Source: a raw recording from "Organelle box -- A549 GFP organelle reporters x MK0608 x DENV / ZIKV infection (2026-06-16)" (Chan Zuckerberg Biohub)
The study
Live A549 human lung adenocarcinoma cells, each well carrying one GFP organelle marker and one mCherry virus reporter, are filmed with or without dengue or Zika virus, and with the antiviral MK-0608 (a chemical inhibitor that blocks viral genome replication) or its solvent DMSO.

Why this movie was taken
It is one of 16 fields of well D6 (Zika virus plus 30 uM MK-0608), with this marker also filmed in Zika/DMSO, uninfected/MK-0608 and uninfected/DMSO wells. It was not chosen for what it shows. Top left: GFP-G3BP1, a stress granule marker (maximum projection, perhaps not the whole cell depth). Top right: label-free phase, one plane. Bottom left: mCherry pAL17, a Zika translocation sensor; from general knowledge, such sensors are anchored in the endoplasmic reticulum and move into the nucleus once cut by the viral protease. Bottom right: merge, GFP green, mCherry magenta. Spinning-disk confocal, 0.353 µm per pixel. Four frames, at 0, 6, 12 and 18 h after the first; filming began a few hours after virus was added, dose not given. Contrast is fixed, gamma 0.7; bright parts can saturate. No bleaching, drift or focus correction. Cells can move, divide or detach unseen between frames.

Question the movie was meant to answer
With virus and MK-0608 present, do the distributions of G3BP1 and the sensor, or the cells themselves, change over 18 h, and how do they compare with the other conditions?

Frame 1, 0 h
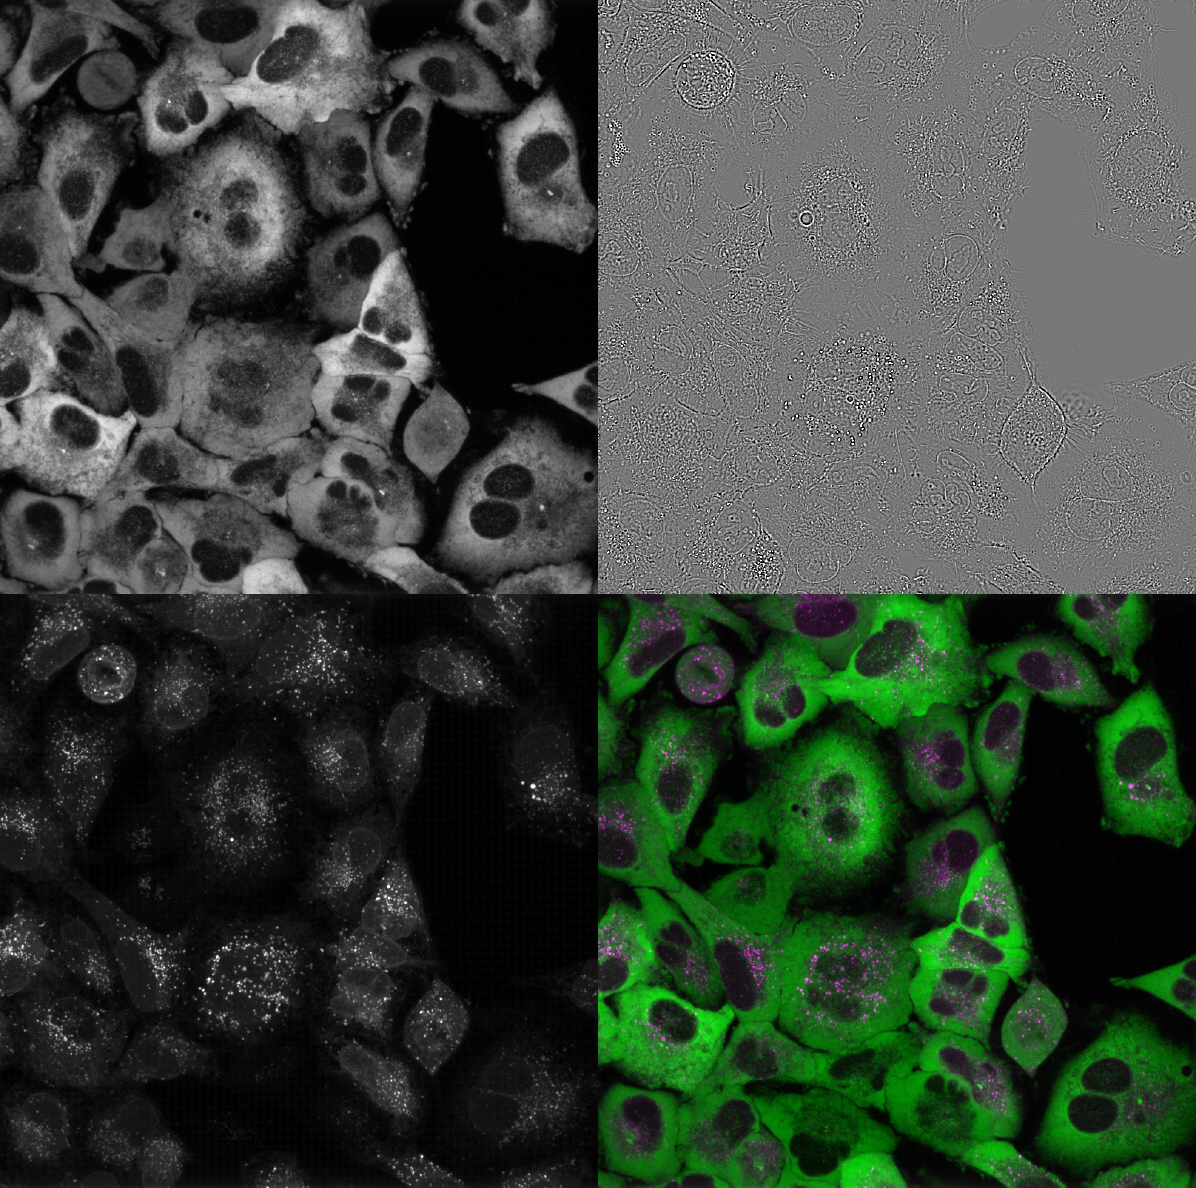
These A549 lung carcinoma cells carry two readouts of Zika infection. G3BP1 is a cytosolic RNA-binding protein that, when translation initiation stalls, condenses with untranslated mRNA into stress granules; in other work, Zika often blunts this response (PMC6613768). The pAL17 sensor should stay anchored at the endoplasmic reticulum, where Zika replicates, until the viral protease cuts it and frees mCherry to enter the nucleus. MK-0608 blocks genome replication, so little protease should accumulate if it works, and the sensor should stay mostly outside nuclei.

At this first time point the cells show no widespread stress response. G3BP1 is spread through the cytoplasm and excluded from nuclei, with only a few small bright foci, such as one beside the nucleus of a cell bordering the gap. The sensor faintly outlines many nuclear envelopes, which are continuous with the endoplasmic reticulum, as expected of uncut, anchored protein. Its brightest signal is in perinuclear puncta, perhaps because some has gathered in lysosomes or aggregates; uninfected wells show the same puncta, so they do not report virus. Many nuclei also hold a faint sensor signal, a baseline that later frames must exceed before cleavage can be inferred.

Cells are mostly spread and attached, several with two or lobed nuclei. One rounded cell has a dark central bar excluding both proteins, probably a metaphase plate, so the culture appears to be cycling. Infection cannot be judged from this frame.

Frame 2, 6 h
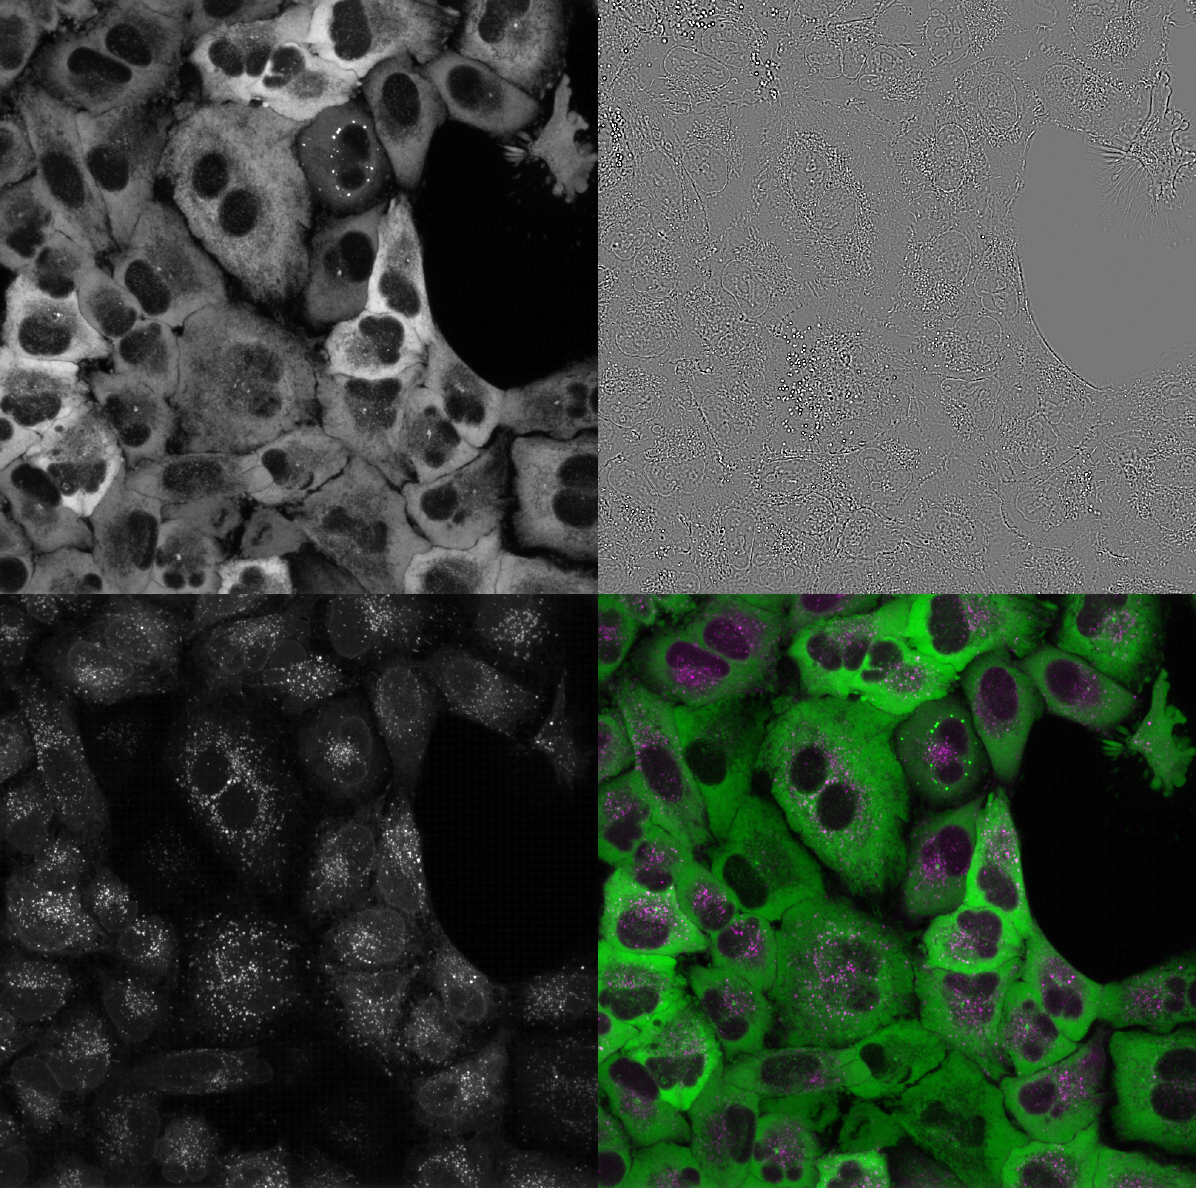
One cell has probably assembled stress granules while its neighbours have not. In a cell with two nuclei or nuclear lobes near the gap, G3BP1 was diffuse at 0 h. What appears to be the same cell now holds about fifteen compact bright foci around a dimmer cytoplasm, as expected if soluble G3BP1 moved into condensates, though falling expression could add to the dimming. Stalled initiation, for example after PKR senses double-stranded RNA, could cause this, but so could stress unrelated to virus. A response in one cell argues against a uniform effect of MK-0608 on translation.

The sensor gives no clear sign of protease activity. In this cell it remains in puncta clustered beside the nuclei, and elsewhere nuclear signal stays close to the faint 0 h baseline. This fits blocked replication, but equally no infection or too little time.

The culture looks healthy: the cells have spread and packed together, narrowing the gap and closing its lower side with a smooth, concave margin.

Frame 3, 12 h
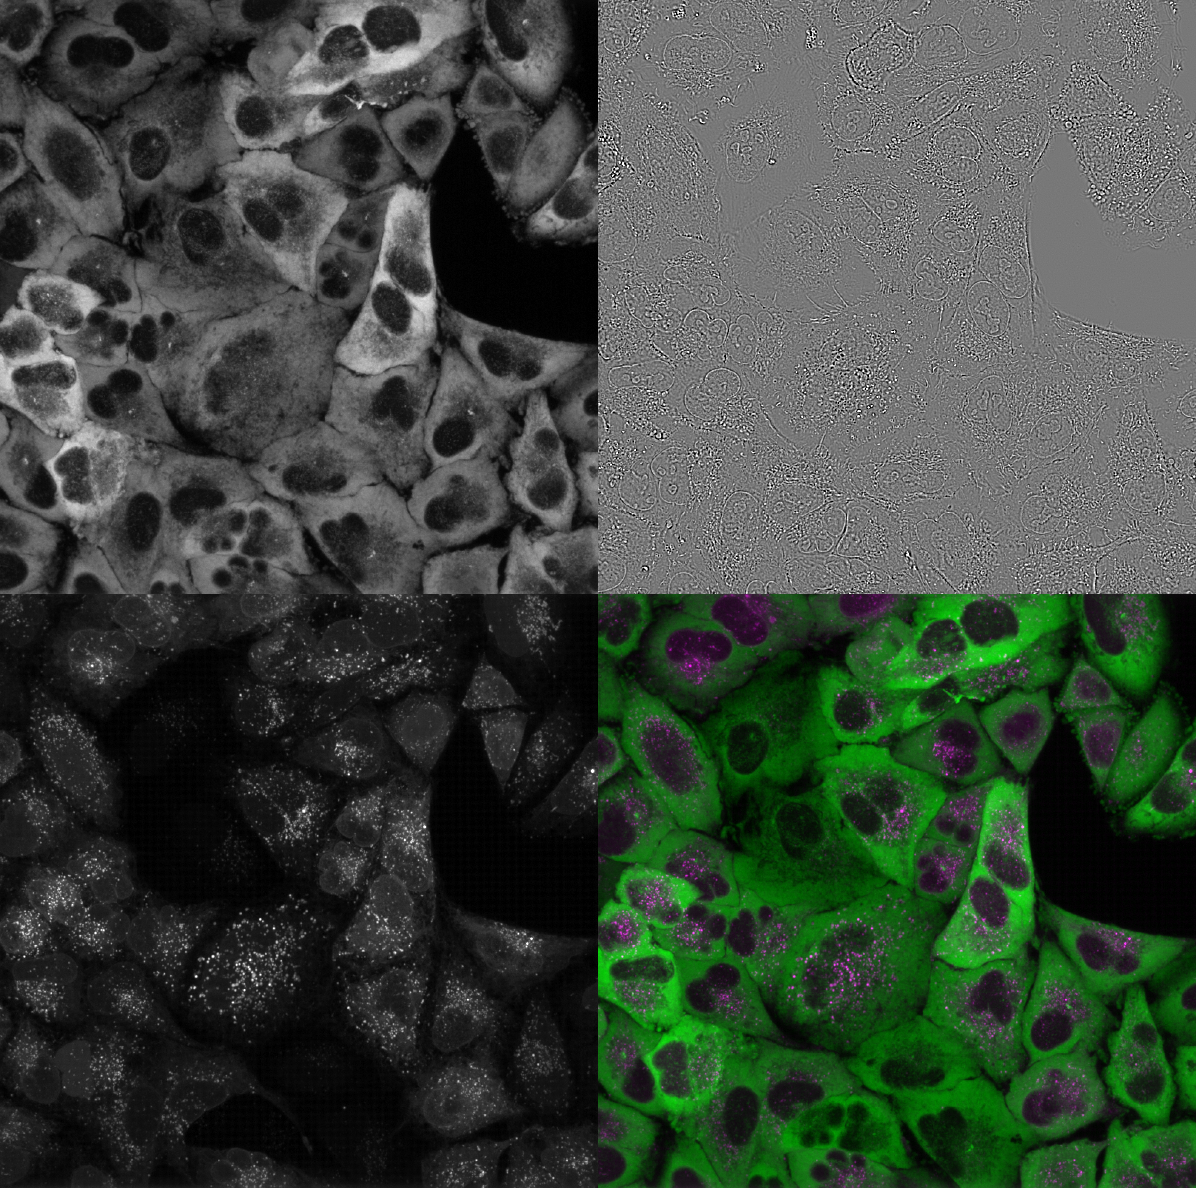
The stress response has not spread, and it was probably transient. No cell now holds a set of compact G3BP1 foci like the one at 6 h. A cell near the same place, with a lobed nucleus and sensor puncta gathered beside it, has diffuse G3BP1. If it is the same cell, its granules dissolved, as they do elsewhere when translation resumes. Because cells have rearranged over six hours, the granule-bearing cell could instead have moved, divided or detached. Either way, there is no culture-wide translational arrest at this time.

The first hint of protease activity comes from a single cell. In a cell with strong G3BP1 and a scalloped nucleus, recognisable from 6 h, the sensor now fills the nucleus evenly and stands at least twice as bright there as in the nearby cytoplasm; at 6 h it mainly rimmed this nucleus. Early cleavage is the likely reading, though one nucleus is weak evidence. Most other cells keep the sensor in perinuclear puncta and the nuclear rim. Two small cells newly at the gap are bright in nucleus and cytoplasm alike, which their expression or thickness could explain.

The cells keep migrating into the gap, now bordered by additional cells. One row back, two small abutting cells with lobed or fragmented nuclei are probably recent daughters. Faulty segregation could give such nuclei, but similar ones were present earlier, so virus or drug need not be responsible.

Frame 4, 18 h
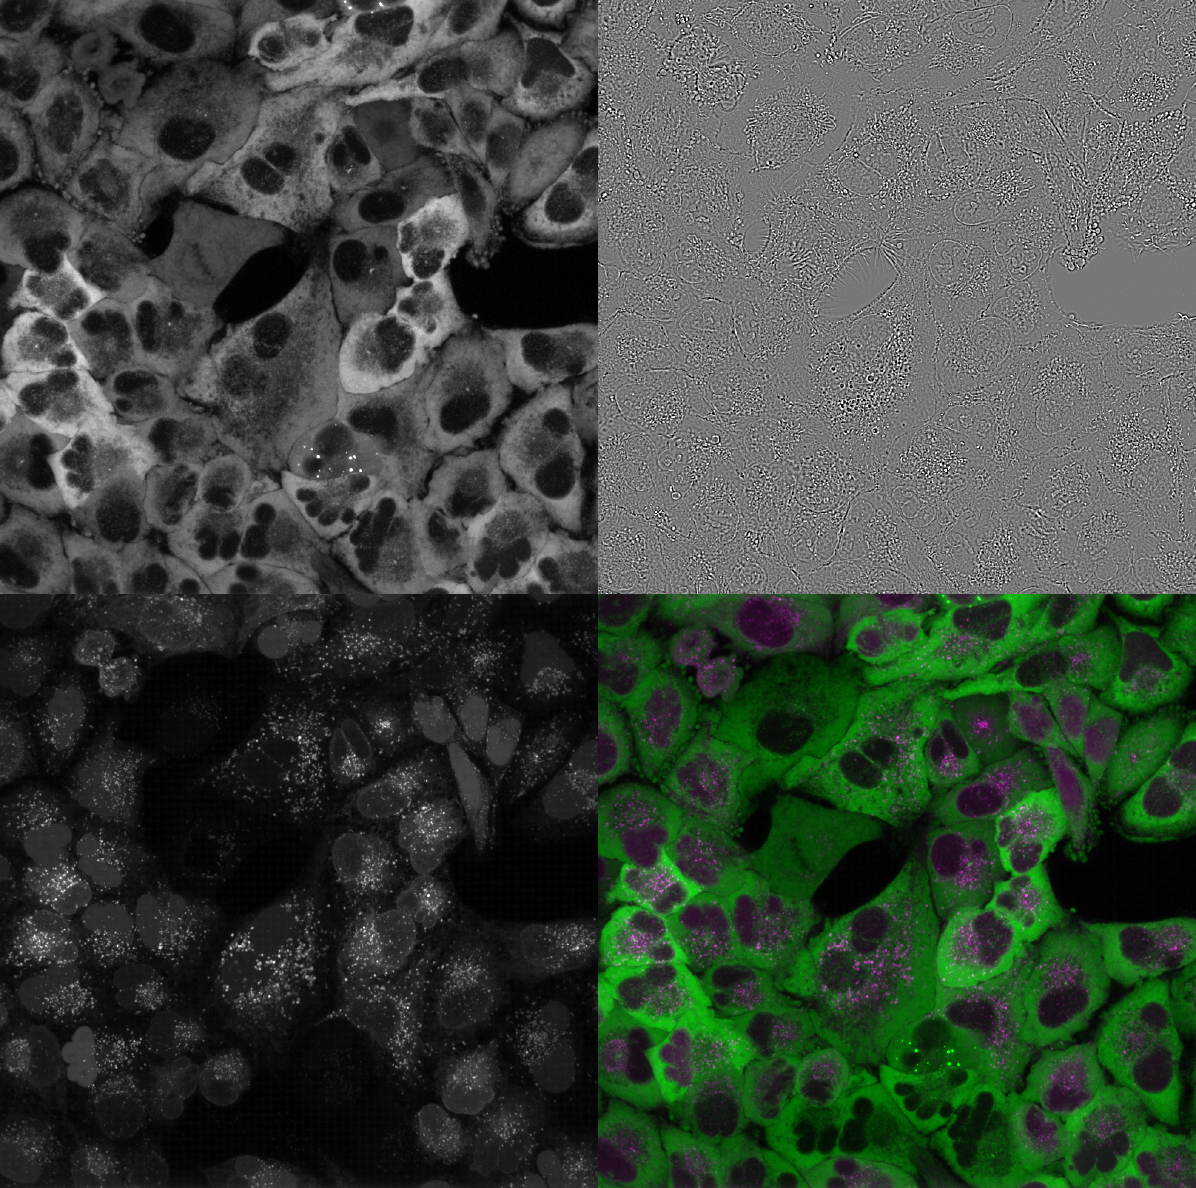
Zika protease is probably now active in a substantial minority of cells despite MK-0608. The sensor evenly fills many nuclei: about a third of nuclear profiles exceed their surrounding cytoplasm by more than twofold, against about a tenth at 12 h and 1 to 4% in uninfected fields at this time. It happens across the field, from slender cells by the gap to rounded and lobed nuclei far from it, so cell shape or focus alone is an unlikely cause. In the scalloped nucleus first seen filling at 12 h, signal has nearly doubled, as expected if freed mCherry keeps entering. Puncta persist beside these nuclei, so much sensor stays uncut or trapped, and many cells still have unfilled nuclei.

Stress granules have probably assembled again, still in isolated cells. Near the large central cell, one cell now holds at least ten compact G3BP1 foci in an otherwise diffuse cytoplasm, and another at the field's edge shows a few. The first has almost no sensor signal, so its protease activity cannot be judged. Most cells with filled nuclei have no foci, so protease activity does not by itself bring G3BP1 condensation.

One cell has contracted, opening spaces beside it. G3BP1 fills it except for a faint central bar, probably a metaphase plate, so division probably continues. The scalloped nucleus has deepened its lobes without visibly dividing, so lobes need not mean failed segregation; a juxtanuclear mass pressing on the nucleus is another possibility. Migrating cells have further narrowed the original gap.

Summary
G3BP1 reports translational stress by condensing with stalled mRNA, while the pAL17 sensor should release mCherry into nuclei when Zika protease cuts it. MK-0608 should limit protease by blocking genome replication. Through 18 h, most cells keep G3BP1 diffuse in the cytoplasm. At 0 and 6 h the sensor lies in perinuclear puncta and faint nuclear rims. At 6 h one cell near the gap holds about fifteen G3BP1 foci, with its nuclei still unfilled by sensor. At 12 h no cell shows a comparable set, so those granules may have dissolved, although the cell's identity is uncertain; one scalloped nucleus has begun to fill with sensor. At 18 h about a third of nuclear profiles are filled, that nucleus among them and brighter still, while puncta persist. Another cell, near the large central one, then has at least ten G3BP1 foci, and one at the field's edge shows a few. The cells migrate and crowd together, progressively narrowing the original gap, and probable metaphase cells at 0 and 18 h suggest continued division.

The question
The sensor changes late; G3BP1 changes only in isolated cells. Nuclei with more than twofold sensor excess over nearby cytoplasm make up 4%, 10%, 10% and 34% of profiles at 0, 6, 12 and 18 h. A second field of this well gives 41% at 18 h. Two Zika/DMSO fields already reach 38 and 71% at 12 h and 56 to 57% at 18 h, with brighter nuclei, while one uninfected field with MK-0608 and one with DMSO show only 1 and 4% at 18 h. Bright G3BP1 foci number in the hundreds per Zika/DMSO field from 12 h, but about thirty in each treated infected field at 18 h, close to the uninfected background of 16 to 39, which includes single juxtanuclear spots. The uninfected fields show no cell with a set of granules like those here. The simplest reading is that MK-0608 delays and weakens infection without abolishing it, and does not itself move either protein. Published work supports this: the compound inhibits the Zika polymerase with relatively modest potency in culture (PMC4862633). Each condition here is one well and one or two fields, so the size of the effect is uncertain, and no independent viral stain identifies infected cells. Cells stay mostly attached, with no widespread death.

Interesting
First, protease activity and G3BP1 condensation separate. At 18 h many nuclei fill with sensor while few cells have foci, yet in Zika/DMSO wells both become common. Condensation may need more viral RNA or a later stage than sensor cleavage. The separation is clear; the explanation is a guess. Imaging every 30 minutes with a double-stranded RNA stain at the end would order the events in each cell.

Second, lobed nuclei are present from the start and also occur in uninfected wells, so virus or drug need not cause them, and a real increase here is not established. One scalloped nucleus deepens its lobes between 12 and 18 h without visibly dividing, as it fills with sensor. In other work Zika replication vesicles cluster beside the nucleus in A549 cells, inside a microtubule cage (PMC13288479), which could indent it; failed segregation is an alternative. A DNA marker with NS3 or double-stranded RNA staining would distinguish them.

Third, the large central cell keeps abundant bright sensor puncta and many contrasty phase granules, and at 18 h its nuclear areas are no brighter than its cytoplasm. It may be an enlarged, polyploid or senescent cell accumulating lysosomes or lipid droplets. Its persistence is fairly sure, the interpretation a guess. LysoTracker, a lipid dye and a senescence assay could distinguish these, and show whether sensor puncta are lysosomal.

